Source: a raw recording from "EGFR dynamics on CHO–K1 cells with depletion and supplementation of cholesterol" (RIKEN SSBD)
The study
Single-molecule TIRF clips of GFP-tagged epidermal growth factor receptor (EGFR-GFP) in living CHO-K1 (Chinese hamster ovary) cells, recorded to examine how membrane cholesterol affects the receptor's lateral diffusion and clustering. Conditions are control and cholesterol-depleted cells, each with and without EGF, and cells given cholesterol back after depletion, with EGF only.

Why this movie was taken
It is one of two recordings of depleted cells without EGF: 1 hour of methyl-beta-cyclodextrin (MbCD, dose unknown), no stimulation. Each movie is a different field, so they are not before-and-after pairs. Single panel; greyscale is GFP fluorescence at the membrane facing the glass. A diffraction-limited spot on a cell can be one receptor or several unresolved ones; spots outside cells may be background particles. The field is 55 µm across (0.072 µm per pixel); 100 frames at 30 per second, about 3.3 s (archive values, not confirmed by the file). Each frame is spatially smoothed, with no time averaging or photobleaching correction. Contrast is fixed within this movie, so brightness cannot be compared between movies. Fine grain and faint lines are probably camera noise.

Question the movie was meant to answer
How are EGFR-GFP spots distributed, and how do they move, in the basal membrane of cholesterol-depleted, unstimulated cells?

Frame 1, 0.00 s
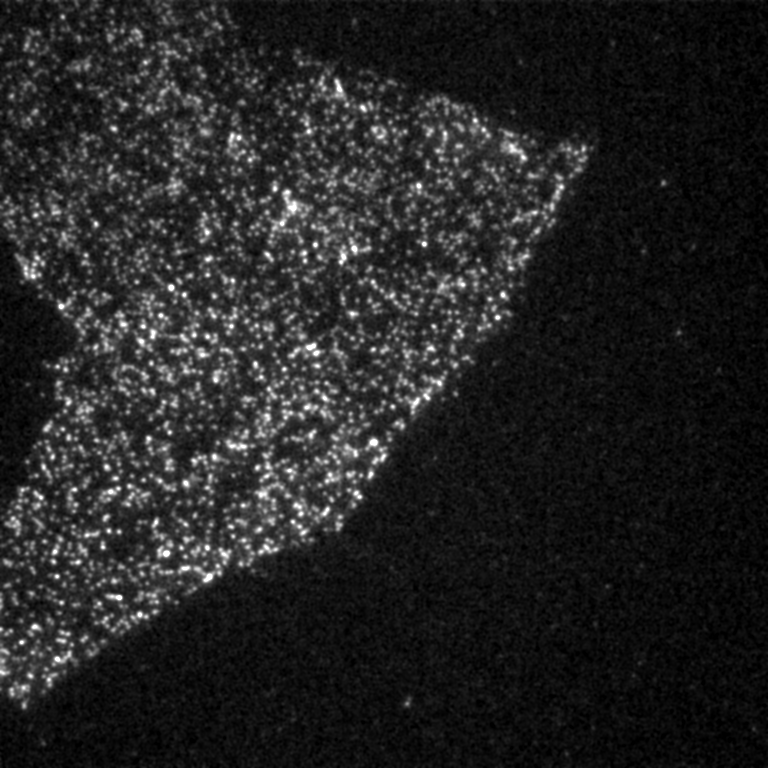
The basal membrane of this CHO-K1 cell holds a dense, almost continuous population of EGFR-GFP. EGFR is a single-pass receptor tyrosine kinase. From other work, unliganded receptors diffuse as a mix of monomers and pre-formed dimers, and EGF shifts them toward active dimers, larger clusters and endocytosis. Here there is no EGF, and an hour of MbCD has already pulled cholesterol from the membrane. The experiment therefore probes how lipid order, and perhaps the actin cortex that depends on it, shapes the resting receptor's movement and grouping.

The cell is still spread and attached, its pointed corner and sharp margins marking where membrane meets glass. Receptors occupy the whole footprint as thousands of spots, most of similar modest brightness. A minority are brighter, either clusters or unresolved neighbours, since crowding this dense makes chance overlap likely. Short chains and small receptor-poor patches break up the carpet, and spots line parts of the edge, where folded membrane could add signal. Toward the upper left the receptors look dimmer, perhaps because that membrane, or a neighbouring cell's, sits farther from the glass. Few spots lie outside the cell. One frame cannot show mobility, or whether depletion caused this pattern.

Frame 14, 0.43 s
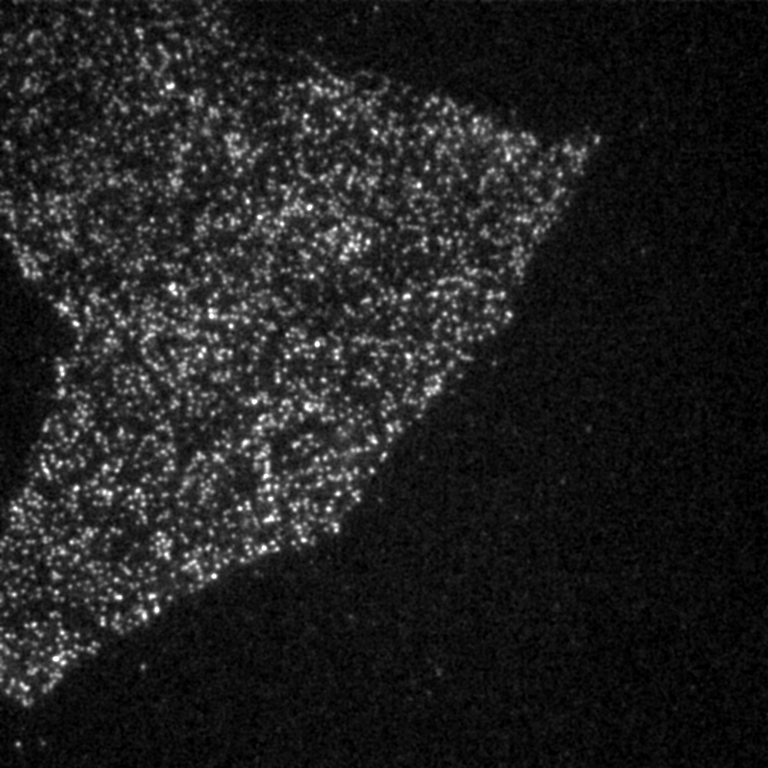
Most resting receptors are mobile in this cholesterol-depleted membrane, but a substantial share hardly moves. Over 0.43 s, EGFR-GFP spots reshuffle across the footprint, yet about three in ten of the brightest spots still have a spot within 0.1 µm of their starting place, against about one in twenty expected by chance. Lateral diffusion is the likeliest cause of the turnover: in unstimulated CHO cells EGFR-eGFP diffuses at about 0.1 µm²/s (PMC6650801), enough to move roughly 0.4 µm in this time, close to the half-micrometre spacing between neighbouring spots here. Held receptors, or sites refilled by others, probably make up the remainder. Blinking, bleaching and chance overlap also change the pattern, so a vanished spot need not have moved or been internalised. The bright streak near the upper margin and a bright patch in the upper interior both disperse, suggesting short-lived groupings or overlaps.

Larger-scale organisation lasts longer. The cell outline barely changes, several receptor-poor patches remain recognisable, and a chain of spots beside one of them holds its place over the later part of the interval. Lifted membrane or cortical barriers could sustain this, but so could chance unevenness, because diffusion this slow needs a second or more to erase it. The movie cannot yet separate these, or show what depletion changed.

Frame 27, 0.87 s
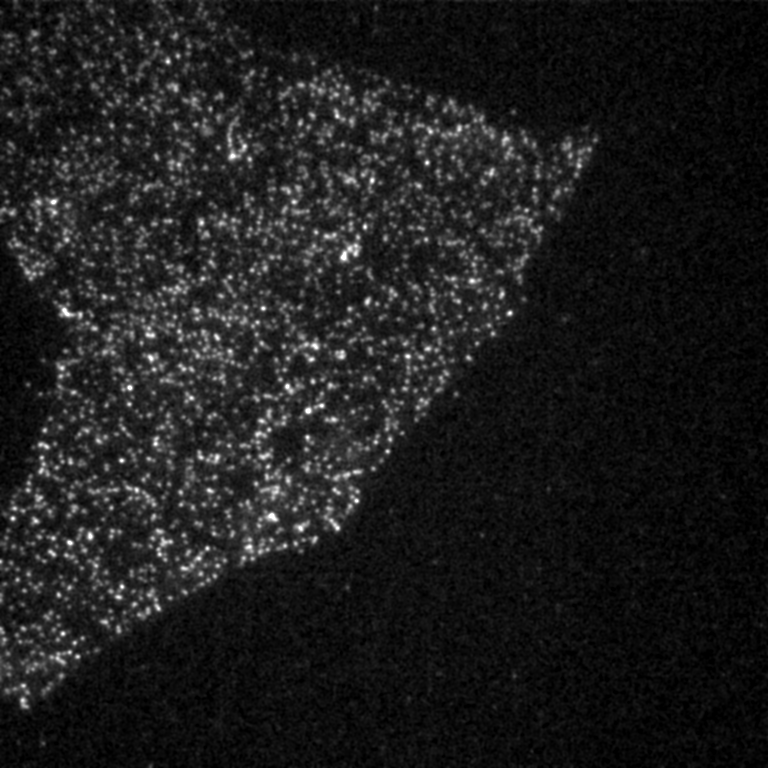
Most resting EGFR-GFP keeps reshuffling, while the held minority now includes a conspicuously bright example. In the cell interior, a loose cluster of spots about 3 µm across gives way to one bright spot by about 0.50 s and to two or three bright, closely spaced spots by 0.67 s. These stay almost in place to the end of the interval while their neighbours rearrange. They are probably slow or confined receptors, perhaps small clusters held at a clathrin structure or cortical corral. In other work, cholesterol depletion stalls coated-pit budding and raises EGFR's tendency to oligomerise without ligand (cited in PMC6650801), but one such site cannot be attributed to MbCD. Convergence is not proven either: surrounding receptors may have drifted off or bleached, leaving the slow ones exposed.

The receptor-poor patch near the lower right margin persists. Individual spots in the chain beside it come and go, yet that strip stays about 1.7 times as bright as the cell average, so receptors exchange through a lasting local enrichment. Lifted membrane or a barrier could preserve patch and strip, but a chance gap this wide could itself take a second or more to fill. The cell edge holds steady, with no sign of retraction.

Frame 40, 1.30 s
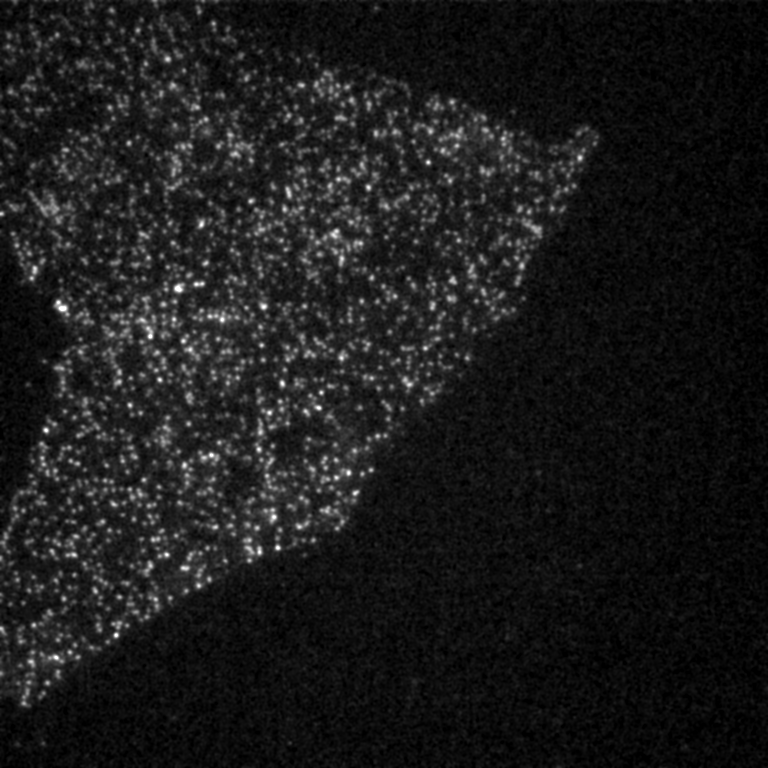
Resting EGFR-GFP shows a range of holding times, some short and some outlasting this interval. The interior group singled out earlier flickers, fading near 1.00 s and brightening again by 1.07 s and 1.23 s, then gives way at 1.30 s to a looser patch of modest spots. Receptors were held or grouped there for well under a second, which fits a leaky corral or repeated chance overlap better than a stable cluster; blinking could add to the flicker. On the left side of the interior, by contrast, a bright spot, at times elongated, stays within about 0.25 µm throughout, a sign of longer confinement or a site that receptors keep refilling. A third bright focus, above it, draws compact by about 1.17 s and stays in place to 1.30 s, so such groupings keep arising without EGF. At the notch in the left margin, a bright focus persists and becomes compact, perhaps a membrane fold or adhesion-edge structure.

Receptors still line the left side of the persistent receptor-poor patch: individual spots exchange, but the border remains. A cortical barrier or lifted membrane is possible, though slow diffusion into a chance gap would look much the same. The cell outline holds.

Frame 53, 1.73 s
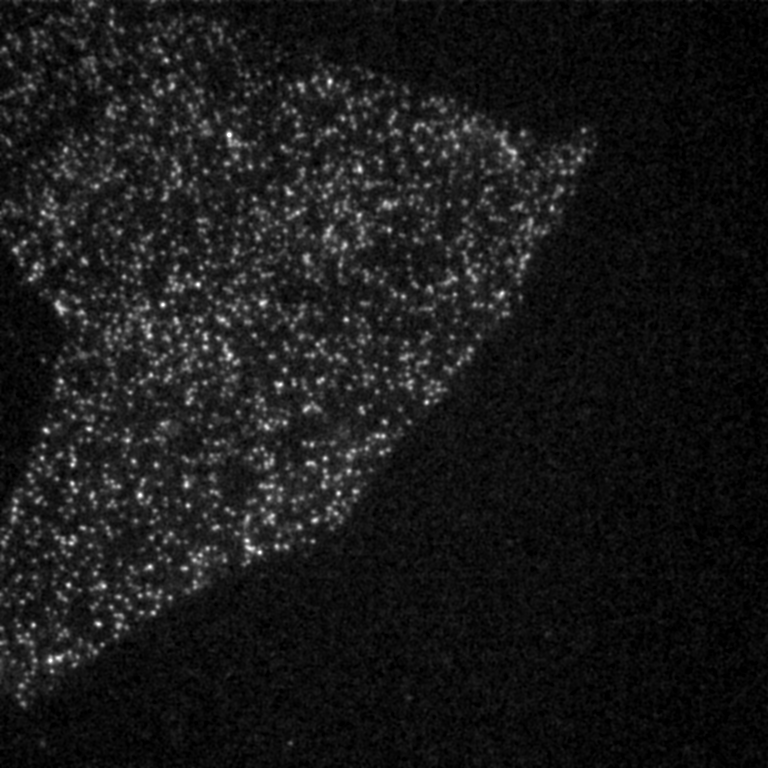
Resting EGFR-GFP continues to be held at a long-lived site within a slower regional pattern. On the left side of the cell interior, the spot that stayed in place through the previous interval brightens by about 1.40 s into an elongated pair and remains within about 0.2 µm through 1.67 s. It dims at 1.73 s but is still visible there. With its earlier part, this hold has lasted about 0.9 s, whereas free diffusion at 0.1 µm²/s would have carried a receptor about 0.6 µm. Two or more receptors are probably trapped together, or successive receptors keep visiting the same trap; a corral, coated pit or adhesion could do this. The dimming could be one receptor leaving, bleaching or blinking, and nothing shows release or internalisation. The other bright interior spot, nearby, fades after about 1.5 s.

The receptor-rich patch in the upper interior keeps its place while its spots rearrange, so receptors exchange through a longer-lived zone, perhaps set by membrane-glass contact, the cortex or simply the slow spread of a chance crowd. The focus at the left notch remains, stretched along the edge, which keeps a fold or adhesion structure plausible there. Fewer bright spots overall probably reflect bleaching. The outline holds.

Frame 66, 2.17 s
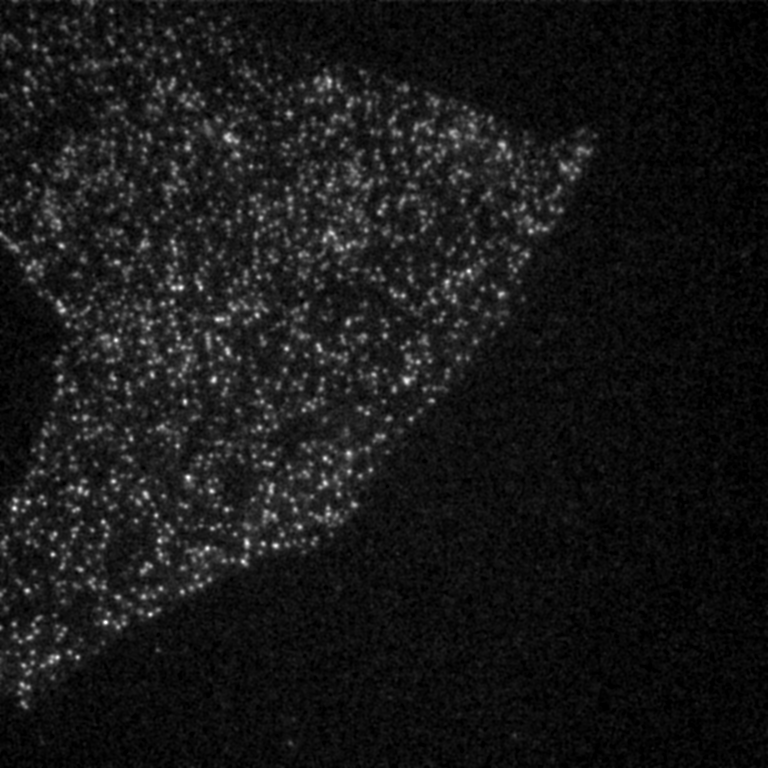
Some resting receptors stay held while most keep exchanging. Near the lower margin, an EGFR-GFP spot at the foot of a short line of spots holds its place throughout the 0.43 s, while its neighbours rearrange. Free diffusion would probably have carried it about 0.4 µm, so these receptors are probably confined by cortical actin, an adhesion edge or a coated pit. Exchange through a fixed trapping site would look the same. The elongated pair in the left interior brightens again by 1.80 s, slides slightly along its length and breaks up only after about 2.0 s, ending a hold of more than a second.

The interior still makes brief groupings. Of two bright spots about 1.5 µm apart at 2.03 s, one dims by 2.07 s while the other brightens where it is, lengthens at 2.10 s and is modest by 2.17 s. The two do not approach each other, so this is not a merger; the lengthened spot lies where an interior focus stood between about 1.1 and 1.5 s, hinting that this place recaptures receptors.

The receptor-poor patch near the lower margin persists, and a bright spot recurs at its left border. Lifted membrane or a barrier remains possible, but slow diffusion around a chance gap is not excluded. The focus at the left notch lasts as a streak along the edge to the end of the interval. The outline holds.

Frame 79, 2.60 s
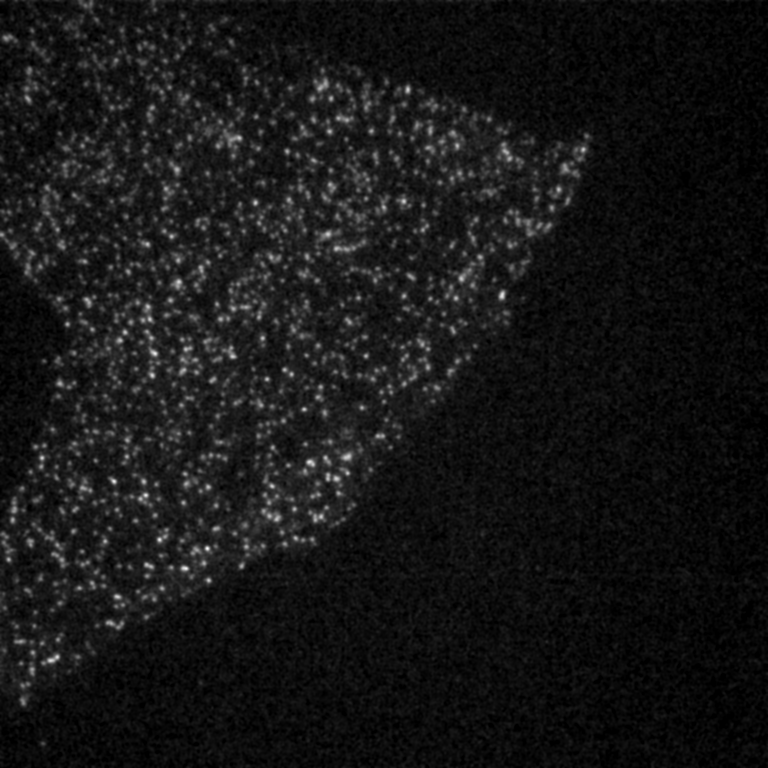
Most resting EGFR-GFP keeps exchanging, and several members of the held minority are now visible at once. Near the lower right margin, a spot stays within about 0.25 µm for the full 0.43 s while its neighbours rearrange, and it brightens around 2.40 and 2.53 s. A second spot near the lower margin, farther left, also holds its place. In the interior, a third spot stays within about 0.15 µm throughout, brightest at 2.40 and 2.47 s and then dimming. All three are probably confined receptors or fixed trapping sites; coated pits, adhesions and cortical actin are candidates that GFP alone cannot separate. In other work, unstimulated EGFR switches among free, confined and immobile states within about a second (PMC4648588), so holds of this length need no special explanation. The brightening could be another receptor arriving or an overlap, so it does not show clustering.

The receptor-poor patch near the lower margin survives, with spots still bordering its left side. Its age does not by itself reveal lifted membrane or a barrier, because receptors diffusing at about 0.1 µm²/s would leave chance unevenness on this scale for seconds. The outline holds, and nothing shows internalisation. None of this confinement can be credited to cholesterol loss from this cell alone.

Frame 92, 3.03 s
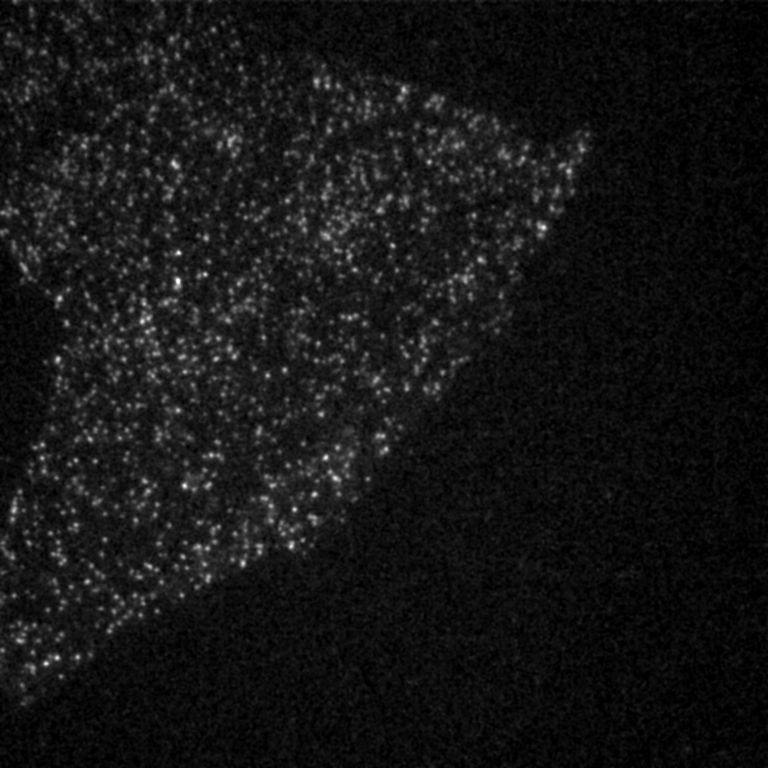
Resting EGFR-GFP gathers again at an interior site that has lit up before. In the left interior, a modest spot gives way abruptly at 2.73 s to a bright focus that stays within about 0.2 µm through 3.03 s, becoming elongated near the end. It lies within about 0.5 µm of foci seen between about 1.1 and 1.5 s and near 2.1 s. Several receptors, or a few unresolved neighbours, are probably held there by a corral, coated pit or small cluster, and the return favours a place that captures receptors repeatedly, though chance arrivals remain possible. A receptor-carrying vesicle reaching the membrane could also appear suddenly, but no outward spread of receptors shows fusion. About 2 µm away, another spot holds its place from 2.90 s.

Farther into the interior, a group compacts by 2.67 s, stays recognisable through 2.97 s, then loosens. The spot near the lower right margin, held until about 2.80 s, is gone by 3.03 s, so its confinement was temporary unless it bleached. Near the lower-left corner, a bright spot has kept within about 0.1 µm almost throughout this interval. Receptors elsewhere keep exchanging, while the receptor-poor patch and outline persist. Confinement here thus ranges from tenths of a second to more than a second; cholesterol's role remains untested.

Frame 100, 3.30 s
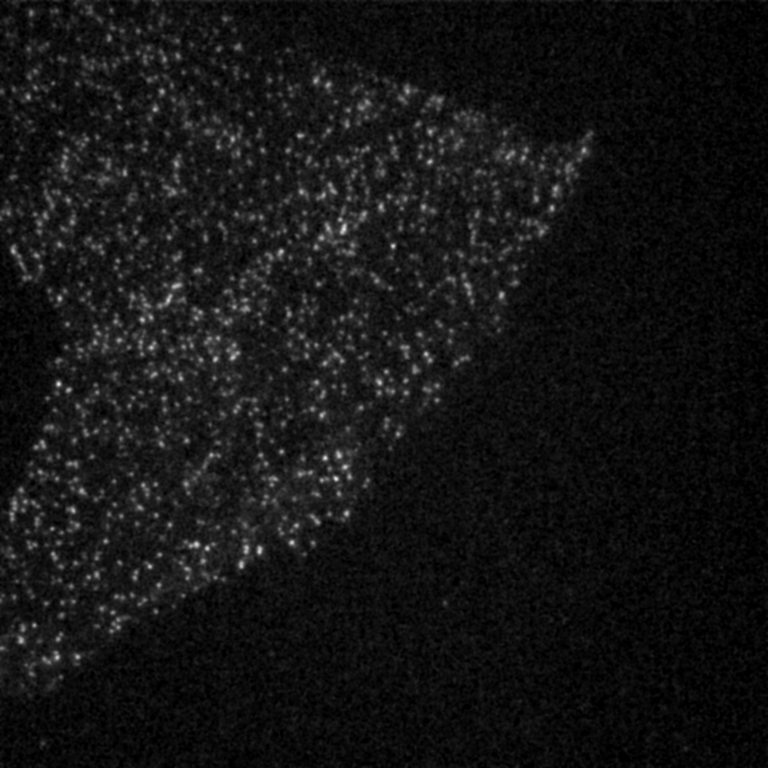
Resting receptors again leave one grouping and form another, while the wider pattern stays put. The bright focus in the left interior fades by 3.13 s, ending its hold of about a third of a second. A bright spot recurs within about half a micrometre from 3.17 s, then lengthens into a streak by 3.30 s. With the earlier foci at this place, that return fits a site that traps successive receptors, though blinking or chance arrival in such a crowded area remains possible.

Near the lower right margin, four or five bright EGFR-GFP spots occupy an area about 2 µm across by 3.27 s and stay in place at 3.30 s. They remain resolved, so this is local crowding or shared confinement, not a merged cluster. Near the lower-left corner, the spot held for about a second is lost by 3.27 s, through escape, bleaching or blinking.

The receptor-rich zone in the upper interior and the cell outline persist. Over 3.3 s, then, depleted, unstimulated membrane shows mostly mobile EGFR, a minority held from tenths of a second to over a second, and regional unevenness that slow diffusion alone could preserve; one depleted cell cannot assign any of this to cholesterol loss.

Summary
EGFR-GFP in the basal membrane of this cholesterol-depleted, unstimulated CHO-K1 cell is mostly mobile, with a held minority and a slower regional pattern. At 0.00 s receptors fill the footprint at about 1.6 resolvable spots per µm². By 0.43 s most of the pattern has turned over, yet about three in ten of the brightest spots still have a spot within 0.1 µm, against one in twenty by chance. Groupings range widely in lifetime: an interior group held from about 0.5 s loosened by 1.30 s, an elongated pair in the left interior held from about 0.8 to 2.0 s, a nearby focus held from 2.73 s until it faded by 3.13 s, and a spot near the lower-left corner kept almost the same place from about 2.0 to 3.2 s. Corrals, coated pits, adhesions, refilled sites or, for the shorter ones, chance overlap could explain these pauses. The cell outline and broad receptor-rich zones lasted throughout; a receptor-poor patch stayed recognisable to about 3 s. EGFR-GFP fluorescence roughly halved across the whole cell by 3.30 s, more like bleaching than internalisation, which was never seen.

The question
The movie answers the question fairly well for one cell. Distribution: EGFR-GFP is dense and spot-like, unevenly spread, with a brighter minority and spots along the edges. Movement: the loss of pattern over time fits mostly mobile receptors diffusing at about 0.1 µm²/s, with roughly a quarter to a third of the signal staying in place on this timescale; other mixtures of speeds could fit too. That rate matches EGFR-eGFP in unstimulated CHO cells (0.11 µm²/s, PMC6650801). Crowding and bleaching defeat long tracks, so these are rough values, and brightness cannot separate clusters from overlap. About a third of bright spots also stay matched over 0.43 s in the single unstimulated control field and the other depleted field, against roughly 60 to 75% in one EGF-treated field each of control and depleted cells. So the recordings hint at strong slowing with EGF but show no obvious change from depletion alone; with one or two fields per condition, a modest cholesterol effect cannot be ruled out.

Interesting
1. One left-interior site lights up repeatedly: near 0.3–0.6, 1.1–1.5, 2.1 and 2.7–3.1 s, within about 0.5 µm. It may trap successive receptors. Such frequent return exceeds what freely diffusing receptors would usually give, but the site was picked out afterwards, so confidence is moderate. Sparse two-colour labelling of EGFR with clathrin would test it.

2. Near the lower-left corner, a bright spot is present for almost the whole movie, and from about 2.0 to 3.2 s it stays within about 0.1 µm most of the time. Successive receptors may occupy a fixed structure, such as a coated pit or adhesion, or one cluster may stay put. Confidence in the hold is high, in its cause low. Imaging with clathrin or paxillin, plus photobleaching of that site, would test this.

3. The receptor-rich zone in the upper interior and the receptor-poor patch near the lower margin outlast individual spots. Lifted membrane or a cortical barrier is possible, but receptors diffusing at 0.1 µm²/s would keep chance unevenness of this size for seconds, so persistence alone is weak evidence. Interference reflection microscopy or an inert membrane marker would test contact; actin imaging and mild latrunculin treatment would test the barrier, with undepleted cells alongside.

